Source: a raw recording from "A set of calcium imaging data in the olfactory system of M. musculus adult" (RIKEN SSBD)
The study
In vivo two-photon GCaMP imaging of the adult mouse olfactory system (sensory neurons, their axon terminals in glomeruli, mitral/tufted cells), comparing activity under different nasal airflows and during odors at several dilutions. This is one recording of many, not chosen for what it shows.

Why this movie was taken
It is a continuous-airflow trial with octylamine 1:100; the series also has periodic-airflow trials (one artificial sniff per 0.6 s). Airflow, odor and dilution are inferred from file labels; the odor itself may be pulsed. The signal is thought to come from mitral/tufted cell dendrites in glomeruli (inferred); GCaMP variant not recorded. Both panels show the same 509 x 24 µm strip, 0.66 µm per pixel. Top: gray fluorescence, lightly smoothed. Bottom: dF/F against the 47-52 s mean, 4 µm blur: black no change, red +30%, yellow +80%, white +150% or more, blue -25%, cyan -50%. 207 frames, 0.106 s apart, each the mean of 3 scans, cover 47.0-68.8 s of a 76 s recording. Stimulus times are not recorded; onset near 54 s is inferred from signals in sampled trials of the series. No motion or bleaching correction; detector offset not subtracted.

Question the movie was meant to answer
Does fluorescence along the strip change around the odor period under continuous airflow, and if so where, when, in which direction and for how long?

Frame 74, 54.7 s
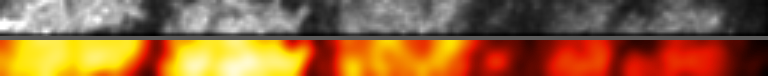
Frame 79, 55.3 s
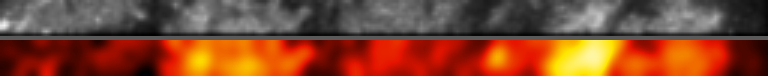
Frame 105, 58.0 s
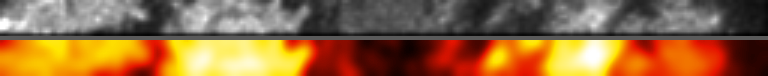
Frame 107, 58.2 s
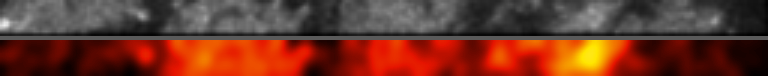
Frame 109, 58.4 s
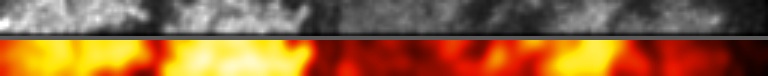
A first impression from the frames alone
The far part fades during the odor train, then climbs higher after the train than its last bursts reached. Frames and notes: far-part bursts shrink from about 145% to 40-55%. After the bursts stop it dips briefly below rest, then ramps without a beat to a 60-65% plateau. Its nearer part also climbs, from about 30% to 95-105%. Inference: the fading cannot be exhaustion of the tufts or GCaMP, because the same tissue later holds more calcium with no visible pulses. One untested idea is that 1:100 octylamine is too strong for these sensory neurons, which then adapt strongly or enter depolarisation block and recover as residual odor falls into their working range. Inhibition that builds during the train and then lifts, or lasting local excitation, would look similar. Established knowledge: strong odor can reduce sensory neuron spiking by adaptation or block, and amines tend to stick to surfaces and mucus.

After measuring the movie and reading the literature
Smell response fades, then returns after the odor
In one small region of a mouse's olfactory bulb, responses to repeated puffs of an amine smell shrank by about 70% under steady airflow (2 of 2 recordings), yet several seconds after the puffs ended the same tissue climbed to a steady level higher than the last puffs had reached.

No cause could be tested here: odor was not measured, and weaker dilutions and sensory-terminal imaging were not available. What can be counted is the pattern.

In the olfactory bulb, each glomerulus gathers input from one type of sensory neuron. The first reader saw the far part of one bright region respond less and less to a train of puffs, then brighten after it. Both halves are real in 2 of 2 continuous-airflow movies. In trial 29 peaks fall from 238% to about 80%, dip to -15% and climb to a steady 104%, 1.3 times the last bursts; in trial 30 they go from 219% to 64%, then 101%, 1.57 times. Motion is about a pixel or less, clipping in the far part is slight, and the third glomerulus stays near rest. The near region climbs too but never above its bursts, and may be a different glomerulus.

In 0 of 2 periodic-airflow movies does the plateau beat the last bursts. There the far part fades only 25% and 18%, although dip and climb still come, to 107% and 87%. The labelled odor strength alone is therefore not a sufficient cause of the fade, and depolarisation block is weakened. Adaptation deprived of pauses fits better, but this is inference from two movies against two, with flow mode confounded with trial order and a slightly shifted plane. Excluding exhaustion altogether is too strong: synaptic depression remains.

The late signal has no beat under continuous flow. In 2 of 2 periodic movies it beats with the sniff, almost three times the pre-odor airflow response, and in the far part comes 0.15-0.17 s later in the cycle than the bursts. Sampling, averaging and motion do not produce this shift. Lingering odor reaching recovering sensory neurons is my preferred reading, at about 60%. Against it, calcium sinks near rest between late bursts, when odor should linger too, unless the tissue is suppressed then. A tonic bulbar after-signal cut by airflow-driven inhibition is a live rival.

The nearest paper opened, PMC8059884, reports concentration-dependent fading of glutamate input and slowly returning responses. A review (PMC8369031) describes neurons that signal only the start of a sniff train, but notes that terminal imaging rarely shows it. Lecoq 2009 and the source paper could not be read; Figure 8 or S8 may plot these trials. What is left as possibly new is the dependence of fading on airflow pattern and the shifted sniff phase of the aftermath, in one strip of probably one animal.

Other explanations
For the fade:
1. Depolarisation block because 1:100 is too strong (15%). For: strong onset, then collapse and later recovery. Against: same labelled dilution fades only 18-25% with periodic flow, so labelled strength alone is not sufficient; concentration at the tissue may differ.
2. Inhibition, or synaptic or presynaptic depression, that builds in the train and then lifts (25%). For: post-train dips (first glomerulus -51 to -65%). Against: lifting alone predicts a return to rest, not about +100%, unless drive persists.
For the late climb:
3. Lasting local excitation or persistent mitral/tufted firing (25%). For: beat-free plateau in 2 of 2 continuous movies; in periodic movies the near region is about 130-150 degrees from the airflow-driven first and third glomeruli, the far part about 90-115 degrees, as airflow-driven inhibition of a tonic signal might give. Against: a dip and 1.5-2.5 s to half-rise come first.
4. Odor arriving late or desorbing from tubing: not separable from residual odor in the nose; counted within b.
For either:
5. Motion, focus, clipping or display (<3%): checks.
6. GCaMP exhaustion: made very unlikely by the later rise in the same pixels. Temporary synaptic depression is not excluded, so 'cannot be exhaustion of the tufts' is too strong.

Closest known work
Nearest opened: PMC8059884. Same: in mouse glomeruli, raising concentration turned sustained inhalation-locked glutamate transients into highly adapting ones in many glomeruli, and some increases returned slowly after offset. Differs: the passages read describe no dip followed by a climb above the last bursts, no dependence of fading on continuous versus periodic flow, and no late sniff-phase shift.
PMC8369031 (opened), review: sensory neuron firing becomes transient at high concentration; adaptation attenuates responses at intervals up to 6-10 s in vitro; sensitive neurons may signal only the start of a sniff train. It also says imaging of terminals in vivo, Lecoq 2009 excepted, mostly shows no such transience, which goes against a simple peripheral reading. No late climb in the passages read.
PMC4585128 (opened): habituation after 30 s odor is peripheral and recovers over minutes; test pulses, slower.
PMC9352350 (opened): amines map putative TAAR glomeruli; nothing found on a late rise.
PMC8275716 (opened): no match for offset terms.
PMC13116878 (opened): airflow-driven responses vary by glomerulus.
Not opened: Lecoq et al. 2009 (PMC6666444, not in the open collection), by title the closest for fading; Matsumoto et al. 2009, odor-induced persistent mitral discharge (reference), resembles rival 3.

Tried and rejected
Projection, averaging and excerpting: frames average 3 scans, about 5.7 frames per cycle. Simulated sinusoids sampled and averaged in that way return phase with SD 2.4-2.6 degrees, so sampling does not make the shift; it does blunt burst peaks. Sniff-period motion is <=0.09 px with r2 <=0.13 in every movie. The late phase agrees over 60 far and 50 near tiles (resultant 1.00; tiles share smoothing and are not independent). ROI placement: 15-px column scans give 64-72% (continuous) vs 16-27% (periodic) between x 645 and 720. The movie stops at 68.8 s, so how long the plateau lasts is unknown.
Went against my readings: near region clips 27-29% at first burst in periodic movies, so its periodic fade (10-13%) is a lower bound and I draw nothing from it; the near region never exceeds its last bursts. My earlier 'late phase roughly opposite to airflow-driven glomeruli' was too broad: about 130-150 degrees near, 90-115 far.
Rejected: rebound in proportion to fading (late means are similar where fades are 18% and 71%); plain amplification of the airflow response (far late phase differs from its own pre-odor phase by about 110-150 degrees); a beat-free plateau as a general rule (2 of 4 only). Not used: exponential fits in the periodic movies, poorly constrained. Untestable: weaker dilutions. The amine/TAAR offset search was refused at the limit.

